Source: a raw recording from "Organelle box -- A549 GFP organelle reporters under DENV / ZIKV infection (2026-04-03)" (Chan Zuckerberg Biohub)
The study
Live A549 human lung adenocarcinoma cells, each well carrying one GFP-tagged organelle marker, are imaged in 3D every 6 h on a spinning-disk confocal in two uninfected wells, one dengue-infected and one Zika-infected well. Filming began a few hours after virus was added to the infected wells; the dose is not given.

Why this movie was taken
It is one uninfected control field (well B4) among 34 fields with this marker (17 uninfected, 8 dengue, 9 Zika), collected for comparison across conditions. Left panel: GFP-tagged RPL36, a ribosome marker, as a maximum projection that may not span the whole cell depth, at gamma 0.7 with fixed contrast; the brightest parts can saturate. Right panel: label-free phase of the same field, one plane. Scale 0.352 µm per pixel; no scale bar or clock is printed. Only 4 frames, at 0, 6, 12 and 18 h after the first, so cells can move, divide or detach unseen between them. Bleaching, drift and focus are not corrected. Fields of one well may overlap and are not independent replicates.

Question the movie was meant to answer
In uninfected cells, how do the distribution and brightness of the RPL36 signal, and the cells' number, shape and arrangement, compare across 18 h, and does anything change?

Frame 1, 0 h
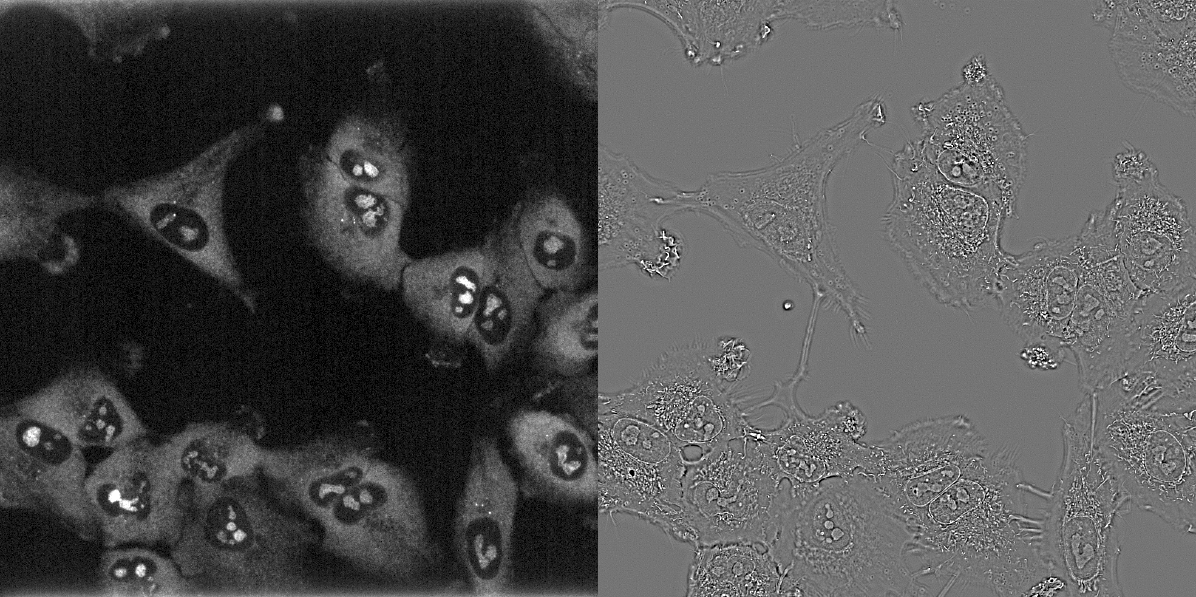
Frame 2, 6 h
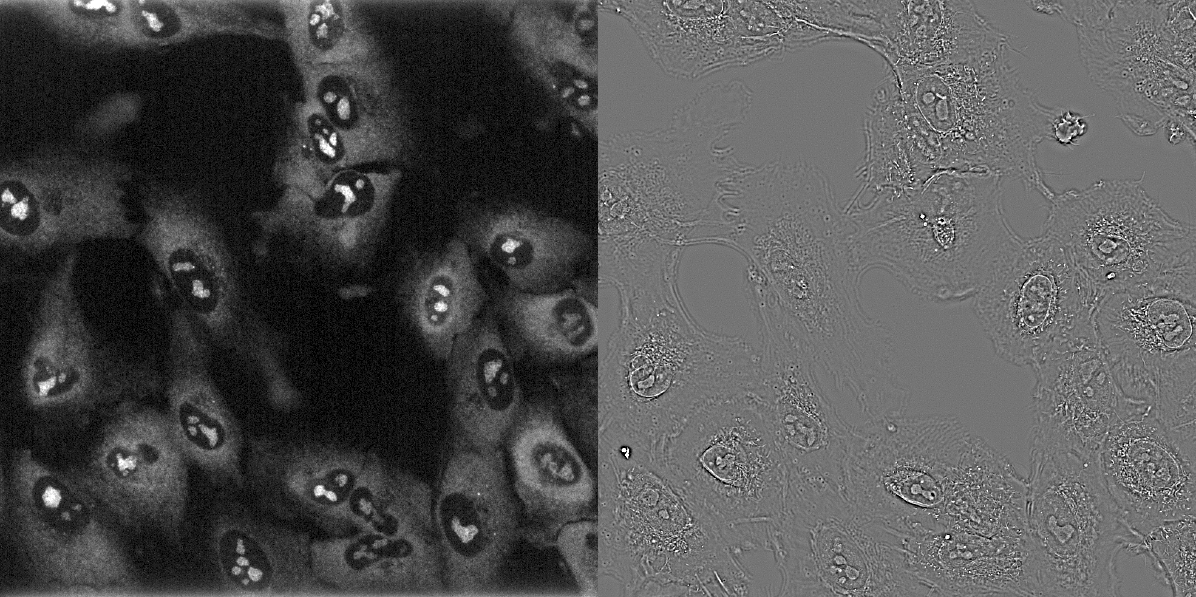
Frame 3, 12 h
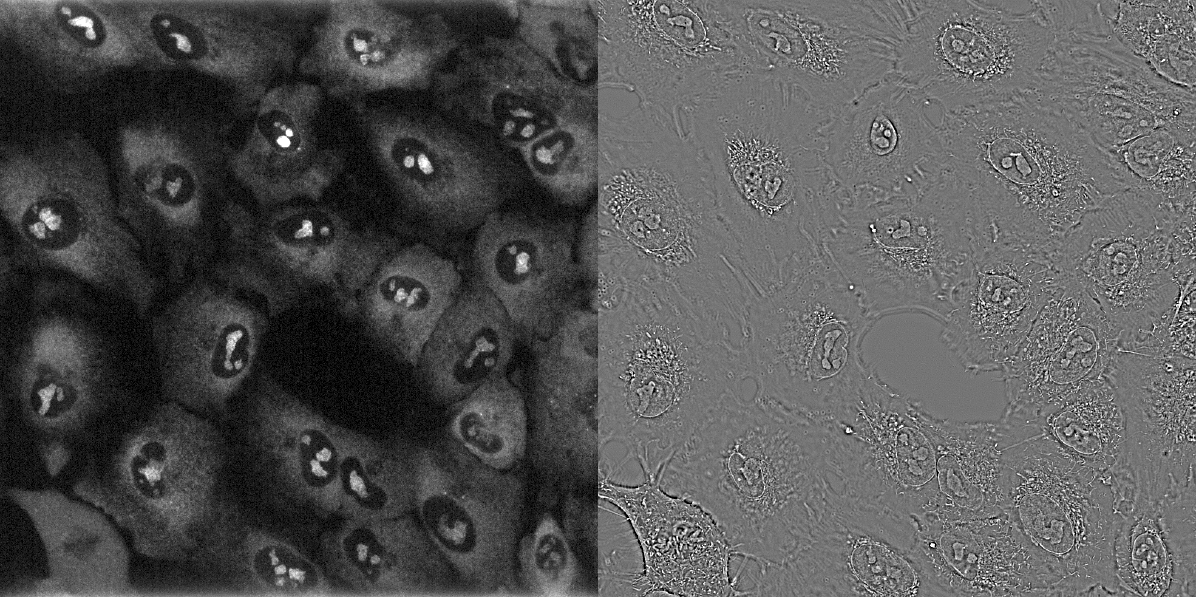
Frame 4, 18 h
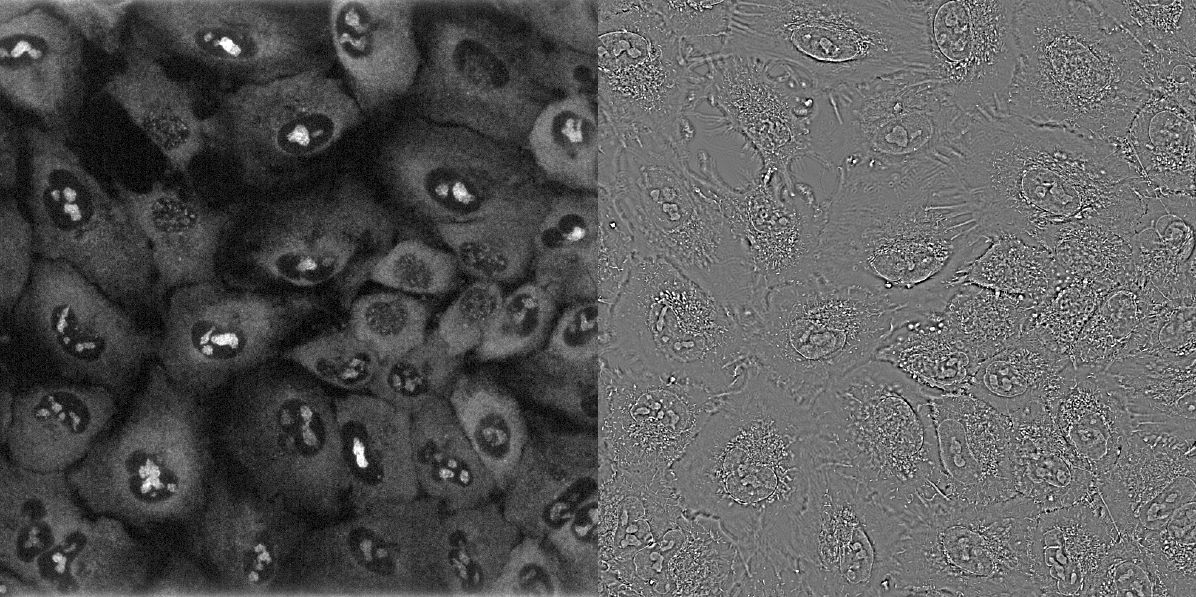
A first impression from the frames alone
RPL36 sits in many fine nuclear spots instead of large nucleoli, probably in early-G1 daughters. Seen: these nuclei lack the usual few bright nucleoli. They hold many fine RPL36 spots in a nucleoplasm that contrasts less with the cytoplasm than in ordinary interphase neighbours. Known: processing factors and pre-rRNA gather in prenucleolar bodies at mitotic exit, and these later merge into nucleoli. Inference: RPL36 marks that stage here. If so, a large-subunit protein enters the nucleus and joins the bodies before nucleoli are competent, so either unassembled RPL36 or inherited pre-60S particles could be present. Nucleolar stress could also scatter nucleoli, but paired occurrence and small cell size favour mitotic exit. This matters for the infected fields, where the same pattern could be misread as a viral effect.

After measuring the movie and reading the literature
Newly divided cells show speckled ribosome-protein nuclei
Six nuclei in one frame hold a ribosomal protein in many faint specks instead of a few large nucleoli, most likely because these cells have recently divided and are still rebuilding their nucleoli.

What cannot be tested comes first. There is no DNA, cell-cycle or prenucleolar-body marker, frames are 6 h apart, and the six cells are in the last frame. Division was never filmed, and body identity is inferred.

Most nuclei here carry a few large nucleoli bright with RPL36-GFP. At 18 h in this uninfected field, six nuclei instead hold many faint specks. Against twelve ordinary nuclei, their largest RPL36 body is smaller (19.5 vs 67.9 µm²), their peak lower (1.43 vs 3.99 times cytoplasm) and their area smaller (140 vs 190 µm²). The specks exceed noise as a group (p=2e-5), but one cytoplasm tile exceeds five of the six nuclei. Lower nucleus-cytoplasm contrast is only a trend (p=0.10).

The six are clustered: each has another as its nearest neighbour (p=0.0002). Yet likeness in brightness, peak or area does not favour those pairs (ranks 4, 5 and 7 of 15), so S5 and S6 may not be sisters.

Stronger evidence for division comes from time. At 4 of 4 sites where an isolated speckled pair has a preceding frame, a single cell with ordinary nucleoli stood there 6 h earlier (main S1/S2; three in other movies). For S3-S6 mothers cannot be assigned. None of nine fine-speckled nuclei remained speckled at its place 6 h later, nor did any of six coarser ones, in which the peak rose in all six and body count fell in five. Matching is by position and is unsure for several. Other cells supply a metaphase plate that excludes RPL36, a still-joined pair and intermediate stages.

Fine-speckled nuclei occur in 4 of 5 other movies, including uninfected, dengue and Zika wells, so this is not a viral sign. Maximum projection could miss a nucleolus or overlay cytoplasm and so lower contrast, but phase also lacks nucleoli in S3-S6. Stress is less likely given one-to-two replacement and clearance.

Best reading: recently divided cells rebuilding nucleoli (about 92%). Prenucleolar bodies are the likely identity (about 70%); many small nucleoli are the main alternative. The nearest paper opened, PMC3347620, already describes such bodies in daughter nuclei with pre-rRNA and 28S rRNA; PMC13571814 uses NPM1 speckles in telophase as a routine score. Only the marker is left as new. Sirri 2016 on inherited pre-ribosomal particles could not be opened. Whether RPL36 arrives as inherited pre-60S particles or as new protein is untested. The practical use is a control: speckled nuclei in infected fields should be checked for recent division before being called a viral effect.

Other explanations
1. Nucleolar stress or dispersal (about 3%). For: it can scatter nucleoli, and no stress marker exists here. Against: one-cell-to-two at 4 of 4 testable sites, 0 of 15 persisting at the site after 6 h.
2. Projection or depth (about 3%). The maximum projection may miss a nucleolus or add cytoplasm above and below the nucleus, which would make a dim, grainy nucleus. Against: phase lacks nucleoli in S3-S6, S5 and S2 have distinct dots, and sharp neighbours lie beside them. It may well cause part of the low contrast.
3. Camera noise made grainier by gamma and reduction (about 1%). Group excess argues against it; per nucleus it is weak. No frames are averaged, and a repeated or spliced frame is not seen.
4. G2/prophase nucleolar break-up (about 1%). Against: small nuclei and one-to-two replacement.
5. Virus: not needed, as the pattern occurs in uninfected wells.
6. Within mitotic exit: many small nucleoli on separate organiser regions rather than prenucleolar bodies (about 25%). Likely for coarser nuclei; not resolved.

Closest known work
Nearest opened: PMC3347620 (passages read), pre-rRNA FISH in mitotic mouse 3T3 cells. It describes prenucleolar bodies up to 1 µm formed in daughter nuclei, and says those of HeLa and other cells may contain 32S pre-rRNA and 28S rRNA. Same: stage and look. Differs: fixed cells, RNA not ribosomal protein. What is left as new: only the marker, RPL36-GFP in live A549.
Others:
- PMC13571814 (passages read): NPM1 speckles in HeLa telophase used as a routine score of nucleolar reformation; other protein.
- PMC4032110 (passages read): Ki-67 and the chromosome periphery; cites Savino 2001 on prenucleolar bodies; no RPL36 in the passages.
- PMC7397901 (passages read): 65 nucleolar proteins move to the mitotic chromosome periphery, 85 do not; RPL36 not in passages read, dataset tables not available.
- PMC9151767 (passages read): pre-rRNA on mitotic chromosomes, RPL3 in the soluble fraction. Its reference list gives Carron 2012 and Sirri 2016 ('Sharing of mitotic pre-ribosomal particles between daughter cells'), not opened; by title Sirri 2016 is probably the true nearest precedent. Title search did not return it.
- PMC3841160 (opened): dyskerin in mitosis; nothing on these bodies in the passages returned.

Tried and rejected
- Sister likeness in main frame 4: negative, ranks 4, 5 and 7 of 15.
- Autocorrelation width: does not discriminate.
- Automatic nucleus count: 1099 clusters in 24 frames, an overcount by eye; no prevalence or duration claimed.
- Nucleoplasm contrast: p=0.10.
- Body counts in the finest nuclei depend on threshold and were not used as evidence.
- A dim nucleus at upper right of main frame 4 (near 481,72) lacks bright nucleoli and clear specks; left unclassified, outside the six.

